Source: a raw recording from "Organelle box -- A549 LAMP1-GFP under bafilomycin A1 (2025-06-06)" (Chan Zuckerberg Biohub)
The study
Live, uninfected A549 human lung adenocarcinoma cells, endogenously GFP-tagged at LAMP1, were given bafilomycin A1 (5 or 50 nM), which blocks lysosomal acidification, or the vehicle DMSO, 3 h or 20 h before imaging began. Nine fields were filmed per condition; fields of one well may overlap and are not independent replicates.

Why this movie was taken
It is one of the fields given 50 nM bafilomycin A1 20 h before the first frame, part of a systematic collection and not chosen for what it shows. Panels: top left, LAMP1-GFP (lysosome marker); top right, brightfield, one plane; bottom left, nuclear stain; bottom right, merge with GFP green and nuclei magenta. Spinning-disk confocal, 0.349 µm per pixel. Only 4 frames, at 20, 21.65, 22.65 and 23.65 h after treatment, so cells can move, divide or detach unseen between frames. GFP is a maximum projection that may not span the cells' whole depth. Fluorescence is reduced in size and shown with gamma 0.7 at a fixed contrast shared with the other movies; the brightest parts can saturate. Bleaching, drift and focus are uncorrected.

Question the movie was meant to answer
How are the LAMP1-GFP signal and the cells' appearance and number arranged at 20 to 23.65 h of 50 nM bafilomycin A1, and does anything change across the four frames?

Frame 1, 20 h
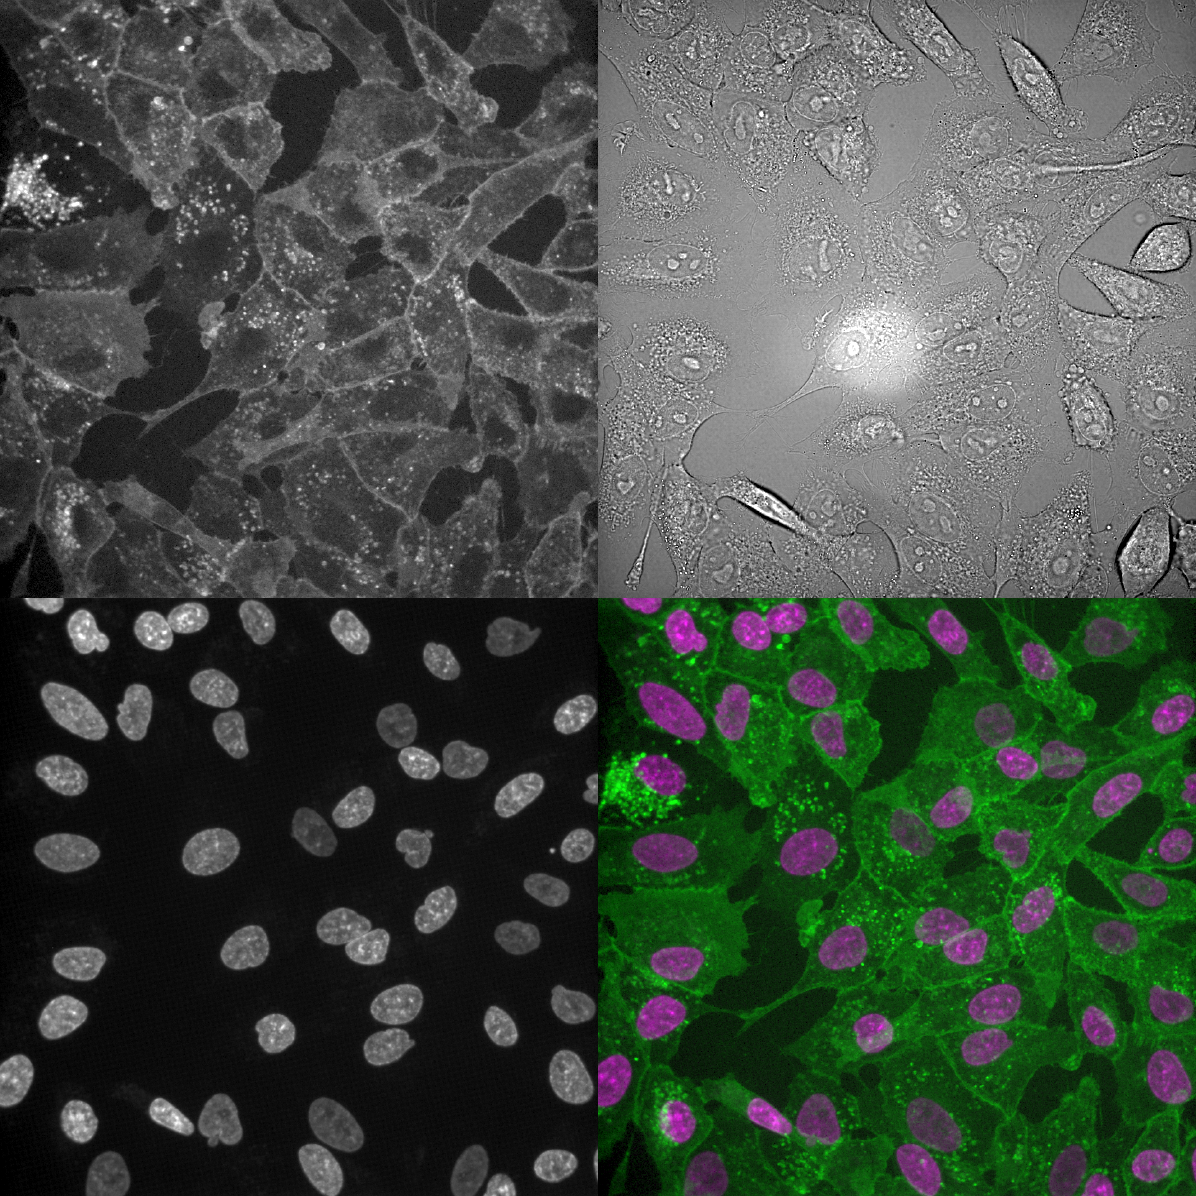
These A549 cells carry GFP on LAMP1, a heavily glycosylated protein of the lysosomal limiting membrane. Normally the V-ATPase pumps protons into lysosomes, so that hydrolases can degrade material delivered by endocytosis and autophagy. Bafilomycin A1 binds the c-ring in the pump's membrane sector and stops proton transport (PMC7979754); in other cells, cargo then accumulates and lysosomes often swell. The series asks how LAMP1 compartments and cell health look after a long block.

At 20 h the cells are still attached and spread, in a patchy sheet with gaps, and every clear nucleus is in interphase, with no mitotic figures. Several nuclei are notched or carry small blebs, but a vehicle field of the same age holds notched nuclei too, so these need not come from the drug. In most cells LAMP1 marks scattered puncta, a diffuse haze and sharp cell borders, so a good share appears to lie at or near the plasma membrane. Most cells in that vehicle field instead gather dense LAMP1 puncta beside the nucleus, with weaker borders. The difference fits lysosome exocytosis or LAMP1 diverted along the secretory route, but one sparser field can't prove a drug effect, and projection and cell contacts also strengthen haze and borders. Cells differ: one at the left edge packs intensely bright, clustered puncta beside its nucleus and has almost no haze or border, while neighbours have few puncta. Brightfield shows granular cytoplasm around many nuclei; vehicle cells look granular too, so this alone doesn't show undigested or swollen compartments.

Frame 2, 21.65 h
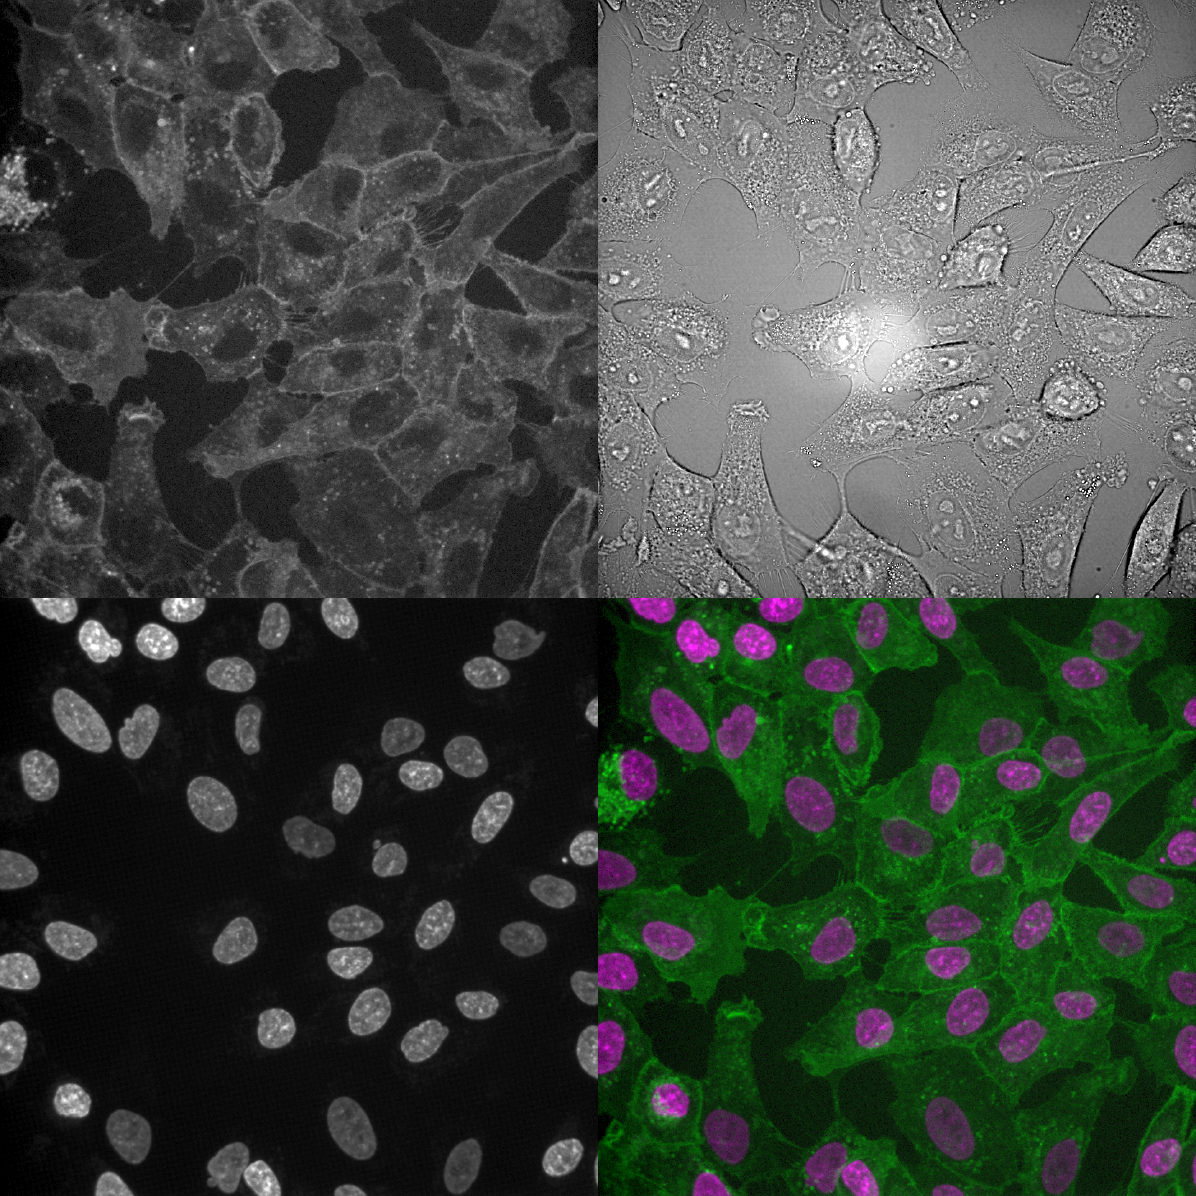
The A549 cells stay motile and attached after more than 21 h of V-ATPase block, and they rearrange rather than die. Gaps widen on the left, and fine strands bridge separating cells in the centre, probably retraction fibres. At the lower left a cell now extends a broad process with a LAMP1-bright, ruffle-like tip, into space left by a slender cell that probably slid away; its dim nucleus has moved up by roughly 15 µm. An upper-right spindle has flattened out. Other cells contract: one right of centre, flat at 20 h, has drawn into a compact, blebbed shape inside a fringe of fibres. A blebbed, elongated cell farther right, already compact at 20 h, has shortened and rounded, but its nucleus is not fragmented. Nuclear number looks similar, with no clear mitosis. In the newly contracted cell, the notched nucleus has turned, and the small round DNA body that touched its edge at 20 h now sits on its other side; they appear to have rotated together as the cell contracted. It may be a tethered bleb or a micronucleus.

LAMP1 puncta are fainter and fewer in most cells, including the large-nucleus cell that was full of them, while borders remain visible. Punctum contrast falls by about 40%, but it falls about as much in a vehicle field over the same interval, so bleaching is a likely contributor and this fade is no evidence that the drug removes lysosomes. The left-edge cell's cluster is dimmer and partly cut by the field edge but still far brighter than its neighbours, so the cell-to-cell difference persists.

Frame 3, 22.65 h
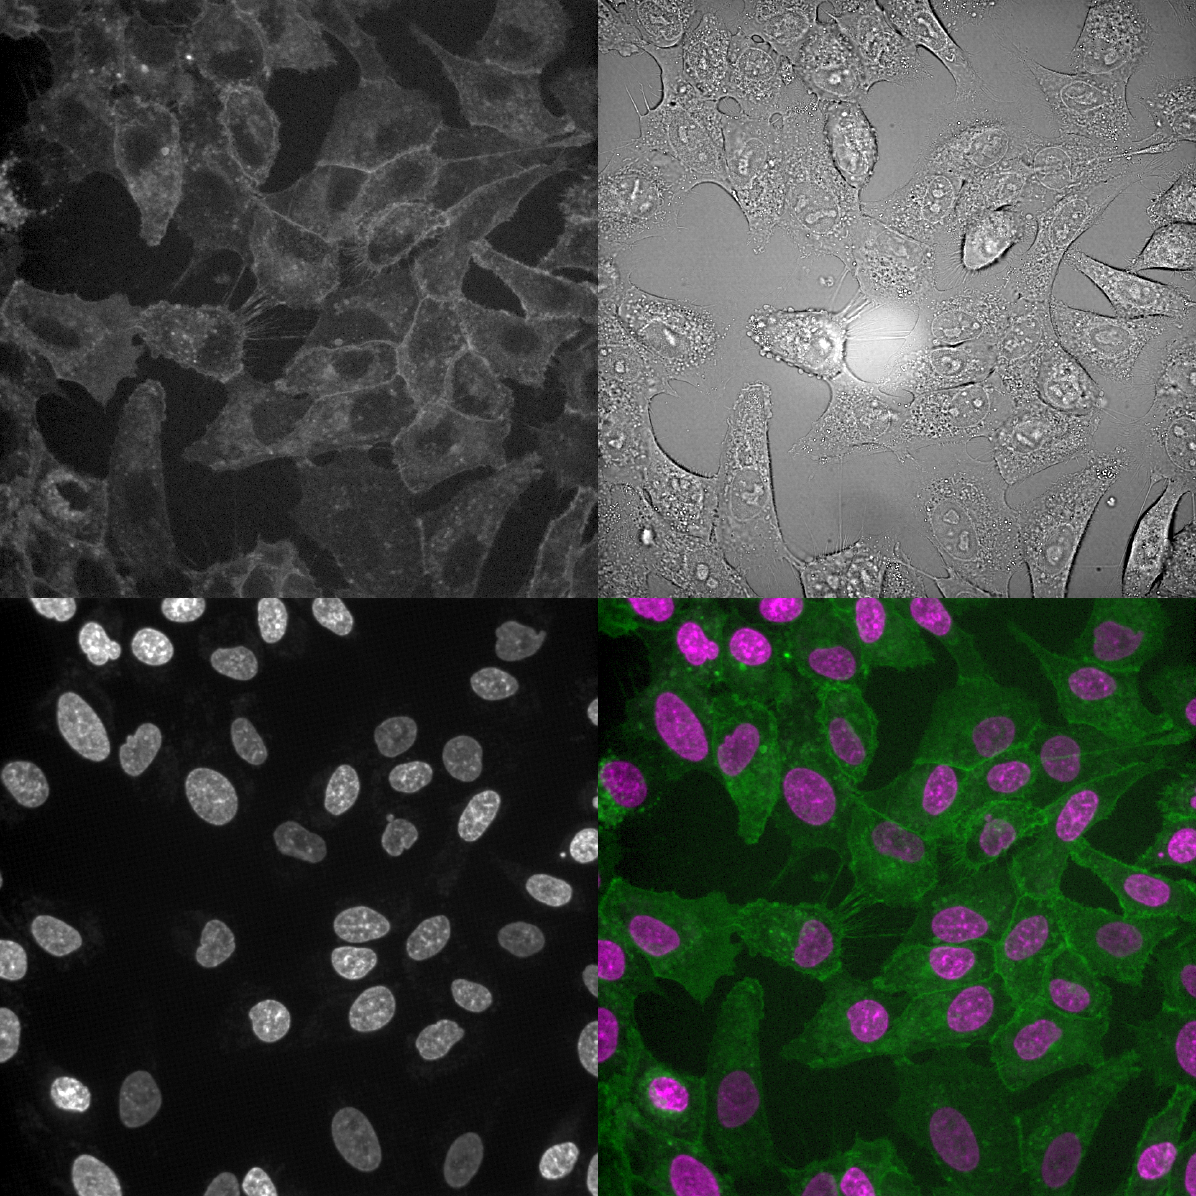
Individual A549 cells contract and re-spread within an hour, so their adhesion and actomyosin machinery still works after 22 h of V-ATPase block, though that does not mean they move at a normal rate: in PC-3 cells, V-ATPase inhibitors roughly halved migration (PMC5703614). The central cell has pulled in its right side, leaving a fan of taut retraction fibres and small surface blebs, and its nucleus is now indented, probably by the same contraction. The compact cell on the right has lost most of its blebs and partly re-spread, so its rounding was not a one-way step to death. The cell with the notched nucleus, right of centre, stays compact and thick. The lower-left cell's ruffled tip has shrunk while still edging forward, and its nucleus has moved about 13 µm up into the process, as in a migrating cell.

The small DNA body stays on the same side of its nucleus, opposite the deep notch that nucleus already carried at 20 h. It is therefore a lasting structure, a tethered bleb or a micronucleus, rather than a product of viewing angle. Nuclear number is about the same, with no mitotic figures.

LAMP1 puncta and haze dim further across most cells, which bleaching or focus could explain. The left-edge cell's cluster is also fainter and smaller, but that cell has shifted farther over the field edge, so this isn't evidence that its lysosomes were lost.

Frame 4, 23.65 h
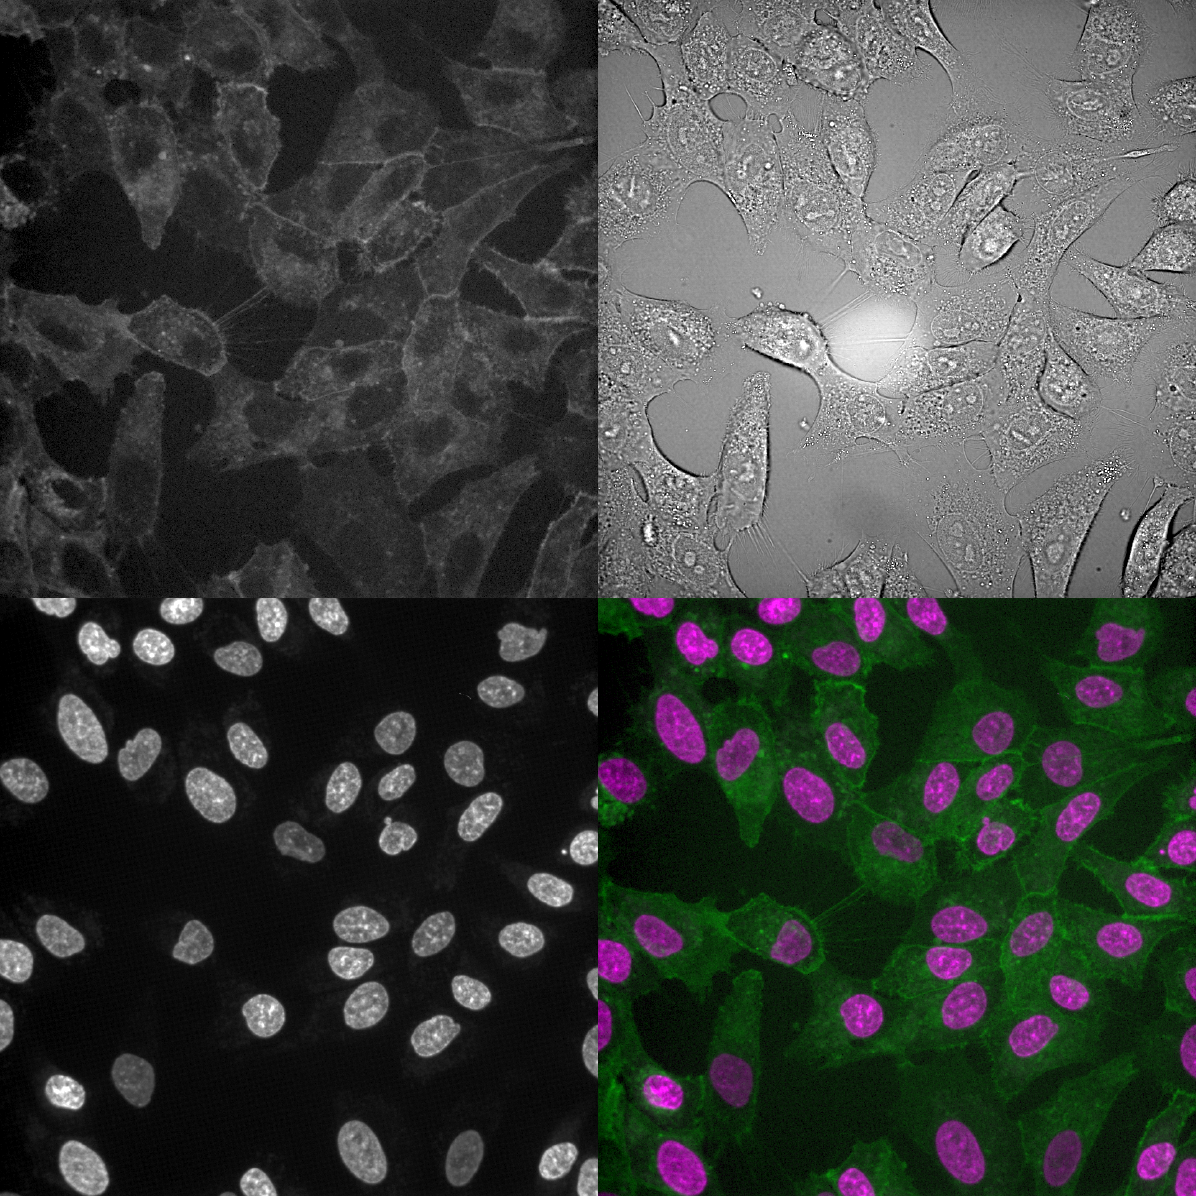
The A549 cells keep retracting and crawling, so contractility and adhesion turnover still work nearly 24 h into the V-ATPase block. The central cell, having released most of its right-hand attachments, has drawn into a compact spindle that still holds its left neighbour and keeps a few blebs along one edge. Only a few long retraction fibres remain, and its nucleus has shifted left by about 8 µm and is still indented. The lower-left cell has pulled up its rear, leaving trailing fibres as its nucleus follows the process by another 7 µm or so, which supports migration. An upper-right cell has withdrawn its long, thin tail, leaving fine fibres behind.

The small DNA body remains against its notched nucleus, and a narrow neck now appears to join them, which favours a tethered bleb over a separate micronucleus. No mitotic or fragmented nuclei appear, and numbers are similar apart from cells crossing the field edge.

LAMP1 puncta and borders fade again in most cells, while several nuclei look brighter. Vehicle fields show the same pair of trends, so GFP bleaching and continued dye uptake are likely contributors, and neither trend can be credited to bafilomycin; lysosome loss remains unproven. The left-edge cell has barely moved and its cluster persists, dimmer but still distinct.

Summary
The V-ATPase acidifies lysosomes so that hydrolases can work; bafilomycin A1 stops it, and LAMP1-GFP reports the lysosomal membrane, not pH. At 20 h, these A549 cells form a patchy, attached sheet with granular cytoplasm. LAMP1 marks puncta, diffuse haze and cell borders, and one left-edge cell holds an exceptionally bright perinuclear cluster. By 21.65 h, puncta are fewer and fainter in most cells while borders persist, gaps widen on the left, a lower-left cell extends a process with a ruffle-like tip, and a cell right of centre contracts as its notched nucleus turns. At 22.65 h, the central cell retracts, leaving taut fibres and an indented nucleus, while a compact right-hand cell has partly re-spread. By 23.65 h, the central cell is a compact spindle, and the lower-left cell has advanced its nucleus and retracted its rear. LAMP1 signal falls throughout. No mitotic or fragmented nuclei appear in the four frames, so adhesion and contractility outlast prolonged drug exposure.

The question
The movie answers this partly. The 20 h frame best shows the arrangement: LAMP1 in puncta, haze and borders, with strong differences between cells. All four frames show attached, granular cells with roughly 47–50 nuclei in view, edge cells included, and no wave of death. Shape and gaps change clearly between 20 and 23.65 h. LAMP1 punctum contrast drops by about 60%, with the sharpest loss between 20 and 21.65 h. It also falls by about 60% in a 3 h vehicle field and further in a 20 h vehicle field, so this decline is not specific to bafilomycin and bleaching probably contributes. Nuclear stain rises in both vehicle fields as well. In the 20 h vehicle field most cells round up by the last frame, while the 3 h vehicle cells stay spread; well or filming stress may matter, and continued attachment here can't be read as a drug effect. The arrangement does differ from vehicle at the start, but one field per vehicle condition at lower cell density can't establish the cause. Four frames could miss divisions or detachments.

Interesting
1. At 20 h, LAMP1 in most cells is scattered, hazy and sharp at borders, whereas most cells in both vehicle fields cluster bright puncta beside the nucleus with weaker borders. A field given 5 nM for 20 h also has many hazy, bordered cells, while one given 50 nM for 3 h keeps large bright puncta. A long block may move LAMP1 toward the surface, but denser cells also show more borders. Confidence is low to moderate. Surface LAMP1 staining without permeabilisation, at matched density, would test this.

2. The left-edge cell carries far more clustered LAMP1 than its neighbours at 20 and 21.65 h, with a smaller, partly cropped cluster remaining at 23.65 h, and almost no haze or border. Similar cells appear in the 5 nM 20 h and 50 nM 3 h fields, so it may belong to a subset that keeps LAMP1 in lysosomes or has a larger lysosomal load. The difference is clear; its cause is unknown. Single-cell LAMP1 measurements, with TFEB localisation and a cargo marker, would help.

3. A small DNA body touches one deeply notched nucleus in all four frames. Between 20 and 21.65 h body and notch appear to turn together as the cell contracts, and a narrow neck seems to join body and nucleus at 23.65 h. It is probably a tethered bleb, with moderate confidence; a micronucleus held close is possible. Notched nuclei and small DNA bodies also occur in vehicle, so drug dependence is unproven. Lamin staining and three-dimensional imaging could distinguish the two.

